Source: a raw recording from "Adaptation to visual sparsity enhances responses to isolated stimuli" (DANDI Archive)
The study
The authors image genetically targeted neurons of the motion-vision pathways in the optic lobe of living, head-fixed Drosophila by two-photon microscopy while the fly views light and dark patterns. They ask how these neurons adapt to stimulus sparsity, that is, whether contrast changes are rare and isolated or dense. The optic lobe consists of repeating columns, neighbouring columns serving neighbouring points of the visual field.

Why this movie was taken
It is one of many recordings across cell types, not chosen for what it shows, and may be uneventful. It shows Mi1 neurons (ON-pathway medulla cells) expressing GCaMP6f (brighter = more calcium) in a female aged 2-7 days (genotype listed as +;UASGC6f;R19F01), in one optic-lobe plane. Top: fluorescence. Bottom: difference from each pixel's median in the clip (grey none, white brighter, black dimmer). The clip covers 0-59.69 s, starting 4.2 min into an 8 min recording; 195 frames, each averaging 4 raw frames (about 0.31 s, using the stated 13 frames/s; a conflicting rate of 3 is also in the file). Background subtracted, smoothed; no motion or bleaching correction added to the authors' alignment. Speckle is photon noise; paired black and white edges may be tissue motion; faint stripes may be stray stimulus light. Stimulus identity and times, and spatial scale, are not recorded; the picture may be rotated or mirrored.

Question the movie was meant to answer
Does calcium in Mi1 neurons change during visual stimulation, when and where in the imaged plane, and in which direction?

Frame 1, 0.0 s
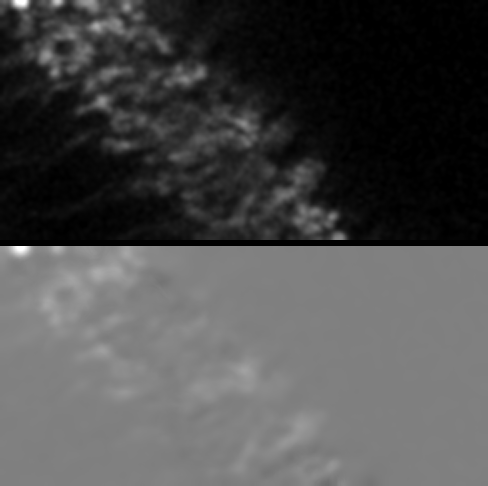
Mi1 neurons repeat once per column across the medulla, so each one reports a neighbouring point of the visual field. In other work, L1 lamina neurons release glutamate and are Mi1's main input; Mi1's ON response depends on both glutamate-gated (GluClα) and GABA-gated (Rdl) chloride channels, and it survives loss of GluClα from ON cells alone, so L1 is not the only source of inhibition [PMC6845231]. Brightening lifts this inhibition, Mi1 depolarizes, calcium enters, and its terminals release acetylcholine onto T4 direction-selective cells [PMC5435463]. GCaMP6f reports the calcium step, slower than the voltage change. The experiment asks how these responses change when contrast events are rare or dense, though what the fly sees here at each moment is unknown.

The plane cuts a slanting band of Mi1 arbors, whose clumped neurites, in places arranged around a dark core, probably belong to successive columns. Faint, thin, roughly parallel processes leave one side, probably axons linking this layer to another; the layer itself cannot be named from this frame.

Calcium is already uneven: several separate clusters along the band sit above their own clip median, strongest in a small spot at the band's upper end, while arbors between them lie near it. That patchiness fits some columns being more active than others. A single frame cannot exclude slight tissue displacement, or early brightness before bleaching, and gives no stimulus timing.

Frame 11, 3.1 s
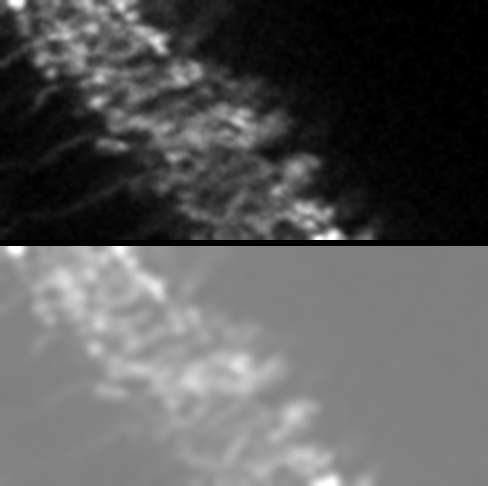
Calcium climbs in Mi1 arbors across many neighbouring columns together. After little change for the first 0.6 s, the whole band starts up within the same 0.6 s; the two ends are furthest above their medians at 1.5 s, the middle has caught up by 1.8 s, and calcium then creeps on to roughly twice the median by 3.1 s. The rise is uneven, strongest in clusters at both ends and in the middle, with a dimmer patch between.

The arbors also change shape between about 2.2 and 3.1 s: the dark core partly fills in and new profiles appear at the lower end, while the tissue moves slightly toward the axon side. That shift may colour the detail of the last second, but most of the rise had already happened before it. Brightening throughout the band, with few dark partners, favours a real calcium increase, and bleaching cannot explain a rise.

In other work, Mi1's response to one full-field light step peaks early and settles to a plateau within 2 s [PMC6845231]. Calcium that is still climbing after two seconds therefore fits repeated or spreading brightening over many columns better than a single step; a change in the fly's behavioural state is another possibility.

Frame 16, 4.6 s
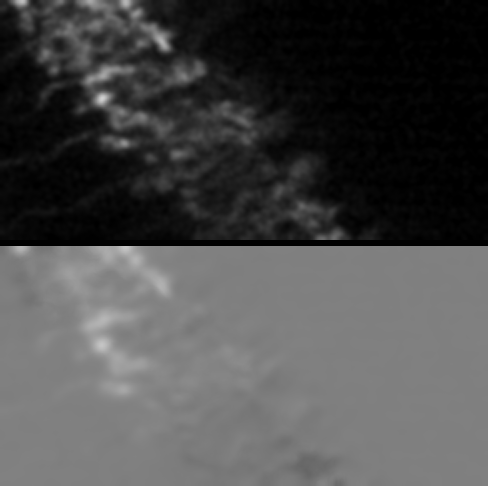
Mi1 calcium holds high and then collapses across most of the columns together. The arbors stay well above their median until about 4.0 s, weaken by 4.3 s, and by 4.6 s the middle is near its median while part of the lower end falls below it. Neurites keep almost the same outline between 4.3 and 4.6 s as they dim, so falling calcium explains this better than tissue or focus drift.

The fall is steeper than the earlier rise, fitting an abrupt loss of drive followed by calcium clearance and GCaMP6f unbinding. Darkening over many columns could do this: L1 would release glutamate again, and chloride channels gated by glutamate (GluClα) and by GABA (Rdl), which share this job in other work [PMC6845231], would inhibit Mi1. The end of a behavioural-state effect remains possible.

Clusters along the axon-side edge and at the upper end stay above median. Those columns may still be driven, but they sharpened just after 3.1 s, so a slight focus shift probably contributes.

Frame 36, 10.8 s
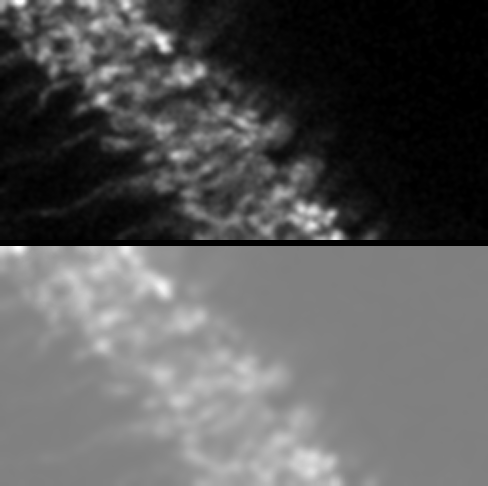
Mi1 calcium falls to a trough, recovers in steps and then jumps across the whole sampled band. By 5.5 s most arbors are below their median, and the axon-side and upper-end clusters that were still bright at 4.6 s have dimmed too. Those columns were therefore probably later to fall rather than steadily driven, although the slight shift still clouds that timing.

Recovery brings the columns back close to their medians together at about 7.1 s. At 8.0 s the lower end rises alone, and 0.3 s later a brief surge lifts the whole band, by 40 to 100% of its median and most in the upper half. It eases by 8.6 s to a modest, fluctuating elevation in which both ends stay above the middle. By 10.8 s, within 0.3 s, nearly every arbor is far brighter, at about twice its median. Neurites keep the same outline through this jump, and thin axons brighten as well, which argues for calcium entry rather than movement.

The small surge could reflect a weaker or briefer ON input, reaching the lower columns first. The abrupt, shared jump fits a widespread brightening that relieves inhibition in many columns at once. A brain-wide state change could also do this, and without stimulus times the two cannot be separated.

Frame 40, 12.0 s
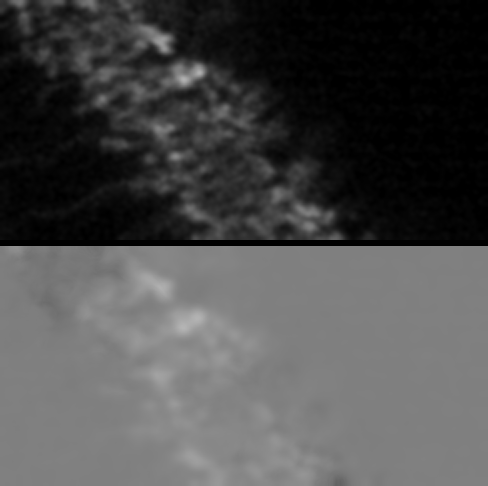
Mi1 calcium stays high for nearly a second, then drops across most of the sampled columns, but not in step. The upper end peaks near 11.1 s and is already fading by 11.4-11.7 s, while the middle and lower columns are still bright. By 12.0 s the whole band has dimmed sharply, with part of the upper end below its median. Neurites and the thin axons largely keep their outlines as they fade, so falling calcium explains this better than movement.

The columns had jumped together at 10.8 s, so the order appears in how long calcium lasts rather than in when it begins. Drive may have left the upper columns first, as the trailing border of a moving or patchy bright pattern would produce, although uneven focus drift could contribute.

One cluster on the edge opposite the axons brightens at 11.7 s as its neighbours dim, and stays above median at 12.0 s. This suggests local, column-scale drive on top of the shared signal. The steep fall resembles the one near 4.3 s, consistent with renewed inhibition, but two falls cannot establish a stimulus rhythm.

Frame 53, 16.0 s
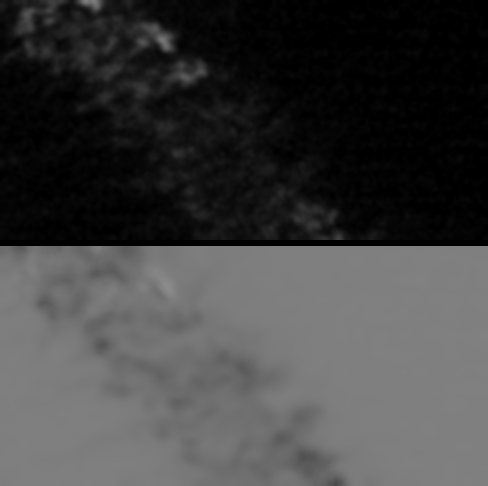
Mi1 calcium completes another trough, surge and collapse, and the columns take part at different times. By 12.6 s most arbors, including the opposite-edge cluster that outlasted its neighbours, have fallen to or below their median, and they stay low at 13.2 s. At 13.5 s the surge starts in the middle of the band, most in the upper-middle columns, while the upper end is still about a third below its median and the lowest clusters lag. By 13.8-14.2 s both ends have joined, and the upper-middle columns peak near 14.5 s. At 14.8 s the upper end is fading while the lower end brightens further; by 15.4 s nearly all have collapsed, the lower-end cluster dimming last.

The upper-before-lower order of the fall repeats the one seen near 11.5 s, with neurite outlines largely preserved, so focus drift now explains it less well. The rise from the middle does not fit one edge entering at the upper end; a bright patch that begins over the middle columns and leaves downward, or patches lit in turn, would fit better.

The deep trough at 16.0 s fits lost drive with restored inhibition. The upper-edge spot then beginning to brighten has a dark partner, so slight movement may contribute. The surges so far are unevenly spaced, giving no clear stimulus period.

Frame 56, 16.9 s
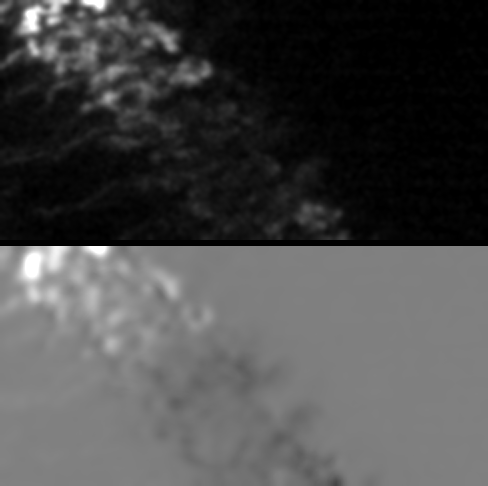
Mi1 calcium surges in only half of the sampled columns. All arbors sit in the trough through 16.6 s, apart from a faint rise at the axon-side corner of the upper end. Within the next 0.3 s the upper half jumps far above its median, strongest at that corner, while the lower half stays below its own.

This is the sharpest spatial split so far. It fits a bright edge or patch reaching one part of the visual field and relieving L1 inhibition there first. A brain-wide state change would be expected to raise both halves. Fixed kinetics also become less likely, since the lower columns rose much more closely with the upper ones near 10.8 s.

The arbors shift slightly, and thin axons beside the still-dim half sharpen, so a small movement or focus change accompanies the jump but cannot account for so large a one-sided rise. The upper-edge spot noted at 16.0 s faded again by 16.6 s, so it was probably movement rather than the start of this surge.

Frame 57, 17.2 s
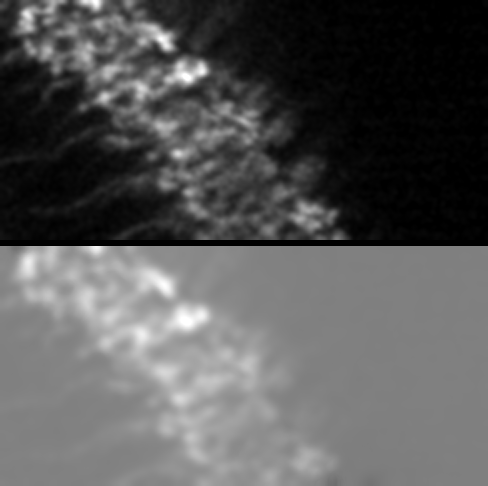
Mi1 calcium spreads into the columns that were still silent, so the half-band surge at 16.9 s was the leading part of a sequence rather than a response confined to one patch. Within 0.3 s the middle and lower arbors go from below their median to clearly above it, and thin axons beside them brighten too. The leading axon-side corner at the upper end has already eased, while clusters on the opposite edge strengthen, so the peak of activity is moving through the array.

Here the upper columns lead the rise itself, whereas near 11 and 15 s they led only the fall. A bright edge crossing the visual field, relieving inhibition column by column, is therefore the likeliest cause. Large patches lighting up one after another would look similar at this frame rate.

The arbors shift slightly toward the axon side. Allowing for this shift, the lowest tip is still at or below its median, so those last columns are probably not yet fully active, while the rest of the band has brightened far more than such a shift could explain.

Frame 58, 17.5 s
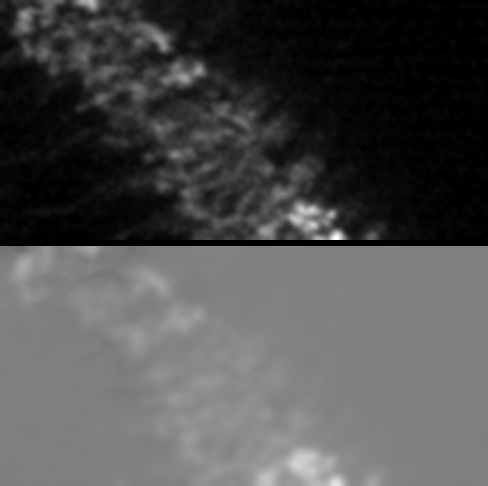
Mi1 calcium now peaks in the lowest columns while it collapses elsewhere, so activity has moved from one end of the sampled array to the other in about 0.6 s. The lower-end clusters brighten far above their median within 0.3 s, just as the upper and middle arbors fall most of the way back toward theirs and the thin axons fade. The opposite-edge clusters that strengthened at 17.2 s have dimmed too, though they stay modestly above median.

Opposite changes at the two ends fit a bright edge or bar crossing neighbouring receptive fields better than a brain-wide state change or fixed column kinetics. The middle columns rise and fall within about two frames. A narrow bright feature, with inhibition returning behind it, could do this. A lasting step is a poorer fit, because Mi1's calcium then settles to a plateau instead of draining at once in other work [PMC6845231], though that was measured with full-field light.

Arbors shift slightly toward the axon side, which may help expose the faint new profile at the lower edge, but neurite outlines otherwise persist.

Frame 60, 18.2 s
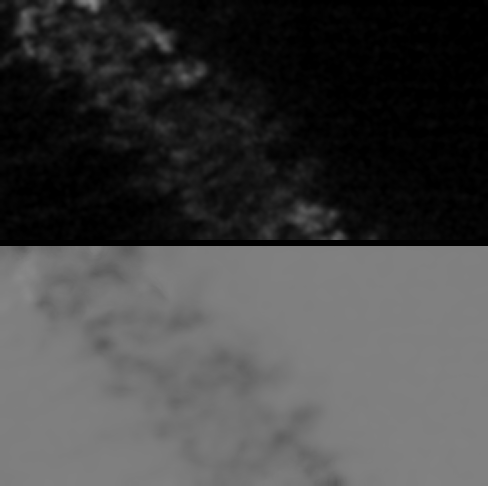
Mi1 calcium now drains from the last active columns, ending a surge that crossed the sampled array in little over a second. The lower-end clusters lose most of their excess by 17.8 s, when most middle and upper arbors are already slightly below their medians. By 18.2 s the lower end has joined them in the trough. The same clusters stay recognizable as they dim, so calcium is falling rather than the arbors leaving focus.

The lower columns' peak is brief, like the middle columns' before it, and no plateau remains, which favours a narrow bright feature over a lasting step. GABAergic feedback from C2, which limits and sharpens Mi1 responses in other work [PMC13211874], could help cut the peak short. The fall probably approaches the speed limit of GCaMP6f, so calcium itself may have dropped faster. Falling below median does not prove active inhibition, because repeated surges may hold that median above rest; renewed L1 inhibition is only one explanation.

The axon-side corner of the upper end, which led the surge, stays faintly above median while fading, through slower clearance, weak residual drive or slight displacement.

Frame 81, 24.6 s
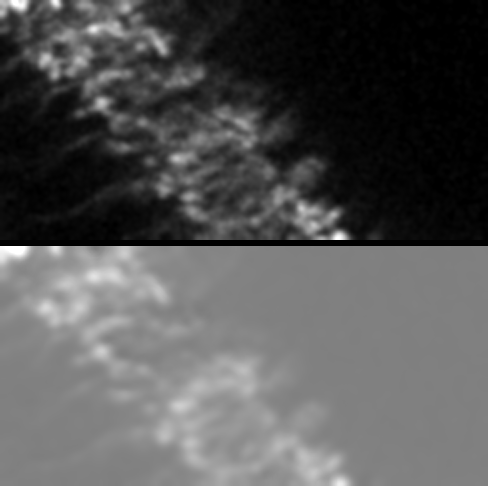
Mi1 calcium rests in a trough, recovers partway, then jumps across nearly the whole sampled array. Most arbors stay below their medians through 20.3 s, while the axon-side corner of the upper end rises above its own. Because that corner strengthens after 18.2 s, slow clearance alone no longer explains its excess; weak local drive could. The tissue also settles into a slightly displaced position from 19.4 s, bringing new profiles in at the frame edge, so the corner's size is uncertain. At 20.6 s the columns step up together by roughly a third of their medians: the two ends reach or exceed theirs while the middle stays below. Activity then eases slightly until 23.4 s.

A brief surge at 23.7 s lifts both ends and the lower-middle columns for one frame. From 24.0 s calcium climbs again in two steps, and by 24.6 s the arbors and their thin axons are far brighter, the upper-middle columns joining last. Outlines stay in place through both surges, so calcium entry explains them better than movement. Widespread ON input in two closely spaced events is the likeliest cause.

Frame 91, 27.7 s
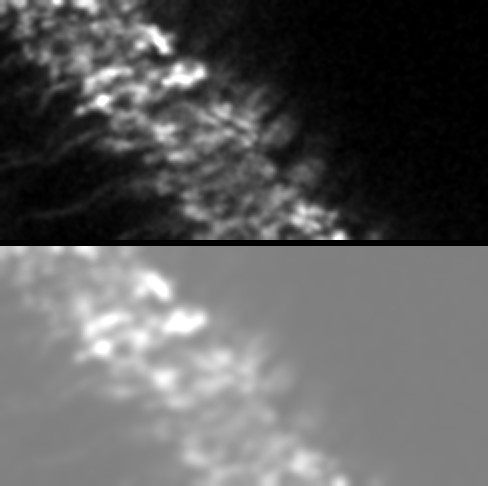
Mi1 calcium eases from the shared surge, splits into separate active zones, then surges again in the upper and middle columns. By 25.2 s most arbors have lost much of their excess without reaching the deep trough that followed earlier surges. The lower columns start up again at 25.5 s and by 25.8 s exceed twice their median; they hold that level for over a second. Upper clusters next to the middle follow from 26.2 s, while the columns between the two zones stay near or modestly above median through 27.1 s and the upper end sinks below its own. The tissue moves slightly away from the axon side as the lower end brightens, so a small focus shift may contribute there, but the lower zone stays bright after much of the shift reverses.

Between 27.1 and 27.7 s, upper and middle arbors jump, most strongly in clusters on the edge opposite the axons, while most of the lower end gains little more. Neurite outlines are largely kept, favouring calcium entry. Sustained local ON input to the lower columns, followed by new input higher up, fits better than a uniform brain-wide change; the second event could be a patch or the start of another sweep.

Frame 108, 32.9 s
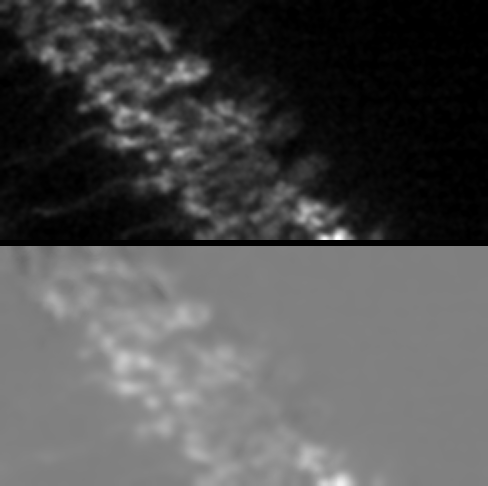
Mi1 calcium reaches its highest level so far and stays raised across most sampled columns for about five seconds, instead of collapsing into a trough as after the earlier sweeps. The elevation is not even. After 27.7 s the upper end sinks back to near its median at 28.3 s while the middle and lower columns stay high, and by 28.9-29.5 s the upper end has joined them.

At 30.2 s the lower and upper-middle columns are brightest; at 30.5 s the lower-middle columns peak at nearly four times their median; at 30.8 s the peak has moved to the upper-middle; and at 31.1 s the upper end surges as the lower columns ease. Activity thus travels from lower to upper, opposite to the sweep at 17 s, in under a second. Calcium is still high at 32.3 s, then drops sharply by 32.9 s, the upper end first, with the lowest cluster staying brightest.

Closely spaced ON inputs, one crossing the visual field the other way, probably keep recharging calcium before GCaMP6f can decay; a raised behavioural state could add to this. The reversed order makes fixed column kinetics unlikely. Outlines mostly persist through the final drop, so calcium is falling, although slight displacement is present too.

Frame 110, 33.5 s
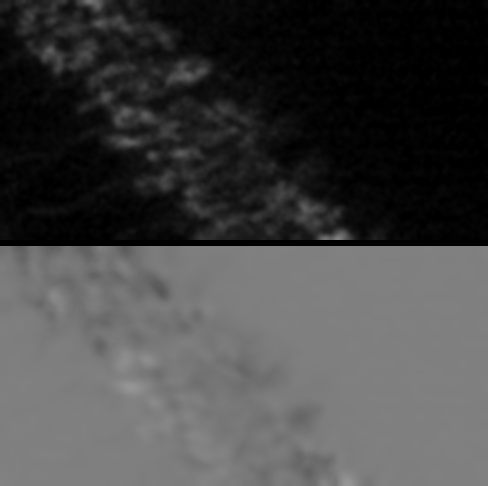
Mi1 calcium keeps draining from the whole sampled array, ending the long elevation. At 32.9 s the upper end is already near its median while the rest is still well above. By 33.2 s the upper end is below and the other columns are near their medians, and by 33.5 s nearly all have dropped below. Thin axons fade too and neurite outlines largely persist, so calcium is falling rather than tissue leaving focus.

The upper end leads by only about one frame, a much closer fall than the end-to-end handover at 17.5 s. This fits drive withdrawn from most columns at about the same time, and from the upper ones slightly earlier, followed by calcium clearance and slow GCaMP6f unbinding. Renewed inhibition could have ended that drive, but so could a waning behavioural state.

Middle clusters on the axon side fall later than the opposite edge, a lag also seen as the first elevation ended near 4.6 s. If the band's thickness runs along the columns, parts of the same Mi1 cells may clear calcium at different speeds after a long load. A small tissue shift away from the axon side accompanies both falls, so a change in the sampled plane could also contribute.

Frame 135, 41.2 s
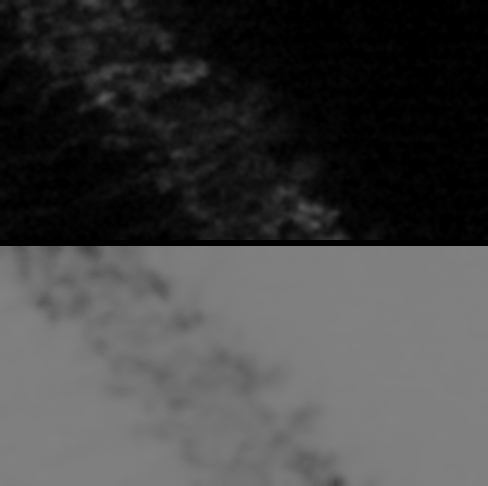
Mi1 calcium rises in several brief, modest waves that begin in different columns, then withdraws into a trough. Most arbors are still below their medians at 34.8 s. At 35.1 s the middle columns rise to about a quarter above theirs while the upper end only reaches its own, and this middle-led elevation flickers weakly until 36.6 s. At 37.2 s the lower columns lead, with the upper end still below median, and at 37.5 s the upper end flares as the lower gain eases; by 37.8 s all have dropped back. These successive frames repeat the lower-before-upper order seen near 31 s, though far more weakly.

Another modest rise at 38.5 s favours the upper-middle columns. By 39.7 s both ends are falling while a cluster on the edge opposite the axons, and arbors across the band beside it, stay high, suggesting local drive. They fade at 40.0 s and join a band-wide trough by 40.3 s that lasts to 41.2 s, too fast for bleaching and consistent with lost ON drive or renewed inhibition.

Each wave lasts only a few frames and peaks far below the long elevation, so ON input was probably weaker, briefer or more scattered. Slight displacement may affect individual profiles.

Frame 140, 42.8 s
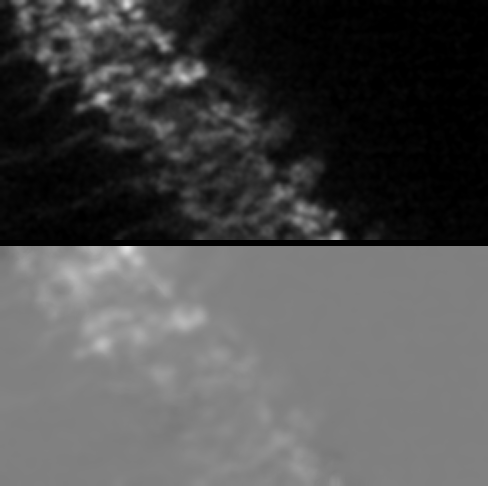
Mi1 calcium rises in two separate waves, and the second runs opposite to the 17 s sweep. The upper end begins recovering at 41.5 s, and at 41.8 s its axon-side corner flashes far above median, with arbors around the neighbouring dark core climbing close to theirs, while the rest of the band stays deep in the trough. By 42.2 s the corner has mostly faded and no columns further down have followed, so this looks like brief, local ON input. The tissue jumps slightly away from the axon side during that one flash, and the corner lies at the frame edge, so movement probably adds to it.

Lower arbors then exceed their medians at 42.5 s as the middle nears its own. Only at 42.8 s do the upper and upper-middle clusters jump, with thin axons brightening too, while the lower end gains little more.

This again gives the lower-before-upper order, making fixed column kinetics unlikely. An edge moving the opposite way, or patches lit in that order, could relieve inhibition like this. Neurite outlines largely persist and the tissue is back in place, so displacement cannot explain the second surge.

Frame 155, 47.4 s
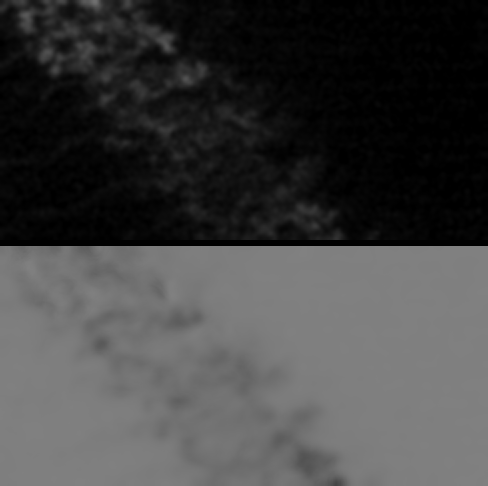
Mi1 calcium passes through an uneven decline, two further surges and then a band-wide collapse. The wave from 42.8 s evens out by 43.7 s as lower and middle arbors catch up. At 44.3 s these have dropped to or below their medians, while the upper-middle clusters stay raised. At 44.9-45.2 s the upper-middle columns exceed twice their median and lower-end clusters rise less, with the middle lagging. The tissue makes its largest shift of the clip here, toward the axon side, so the size of this surge is uncertain, but many arbors remain raised at 45.8 s, after most of the shift has reversed.

At 46.5 s nearly the whole band surges once more with the tissue almost in place. By 46.8 s the lower and middle columns are back near or below median while the uppermost columns rise further, and by 47.1-47.4 s they collapse too. Activity therefore leaves the array from lower to upper, as in the rise at 42.5-42.8 s, consistent with edges or patches relieving inhibition in that order.

Outlines hold as arbors and thin axons fade, so the final fall is calcium leaving. The lowest cluster's deep deficit may partly reflect its high median, because the difference is not normalized.

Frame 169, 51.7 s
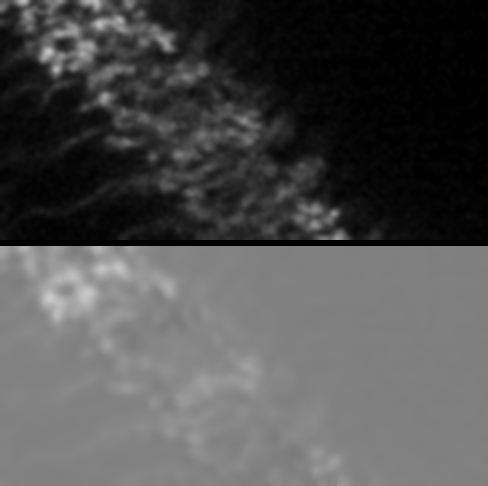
Mi1 calcium settles into a sustained trough, then rises in two events that cross the array in opposite orders. The whole band dims further by 48.0 s and stays low through 49.5 s, near a third of its median. This levelling suggests that clearance and GCaMP6f unbinding had largely finished, with too little ON drive to recharge calcium. The clip median therefore probably lies well above the cells' low-activity level.

At 50.2 s the lower end and opposite-edge middle clusters rise modestly above median; 0.3 s later they have slipped back and the upper end is about half above its own. By 51.1 s nearly all are below median again. At 51.4 s the upper end, most strongly around its dark core, rises while the lower columns are still well below median, and at 51.7 s calcium surges across the rest of the array, with thin axons brightening too.

Outlines largely persist and the shifts are small. Two ON features crossing the visual field in opposite directions, or patches lit in those orders, could do this. The weaker rises after a long quiet period do not show adaptation, because stimulus strength is unknown.

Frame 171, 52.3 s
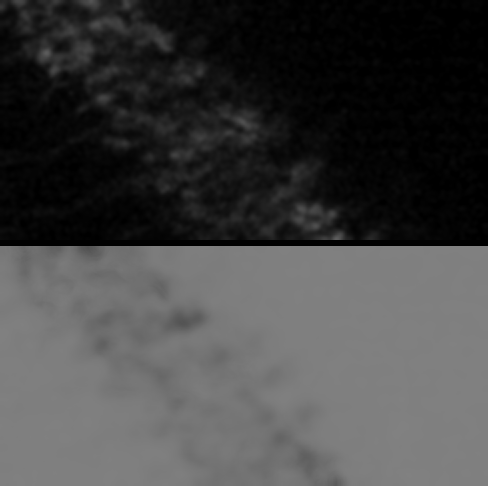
Mi1 calcium collapses within about 0.6 s, but the columns do not let go together. By 52.0 s the upper end, including the arbors around its dark core, has lost more than half of its excess, and thin axons have faded. The lowest clusters gain slightly over that step, then fall below median by 52.3 s with nearly all the others. The upper columns, which rose first at 51.4 s, also fall first, so activity passes down the array as it did near 17 s, though more weakly. A passing bright feature, or separately lit patches, would produce this.

Upper-middle arbors drop below median first, but they were only weakly raised at 51.7 s, so that early crossing does not establish an earlier loss of drive.

Outlines persist as the arbors dim, so calcium is falling, probably near the limit of GCaMP6f's decay. No plateau follows, which fits a short ON input better than a lasting step; renewed inhibition could hasten the fall.

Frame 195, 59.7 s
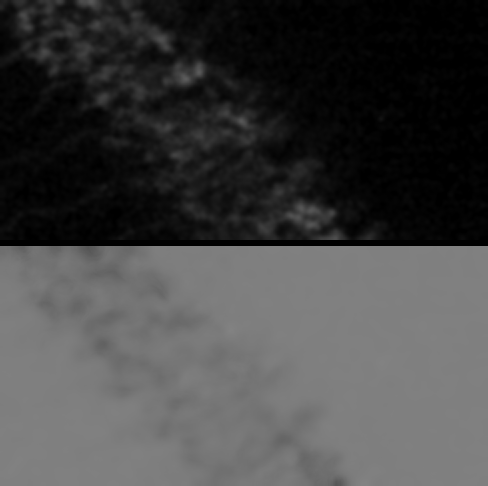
Mi1 calcium surges once more, sinks to its lowest level of the clip and then recovers only weakly. At 52.9 s most of the band rises to between a tenth and a half above its median, nearly as strongly as at 51.7 s. The upper end fades at 53.2 s while the lower columns stay high, and all are below median by 53.5 s, the lower end last: the same order of withdrawal as at 52.0 s. From 53.8 to 55.7 s the whole band lies in a deep trough, at less than a third of its median. Calcium then recovers in two weak bouts, one near 56.6-56.9 s in which the lower columns reach their medians and the upper end lags, and one near 59.1 s that lifts upper and upper-middle columns slightly above theirs. By 59.7 s all are below again.

Brief ON input at 52.9 s, then weak or scattered input, probably explains this. The trough floor stayed near 44% of the median until about 35 s, then fell stepwise to about 30%. Steady bleaching would have lowered the early troughs too, so less residual drive or slower adaptation may contribute, but stimulus times are needed to tell reduced responsiveness from fewer or weaker contrast changes. Outlines mostly persist, so displacement is secondary.

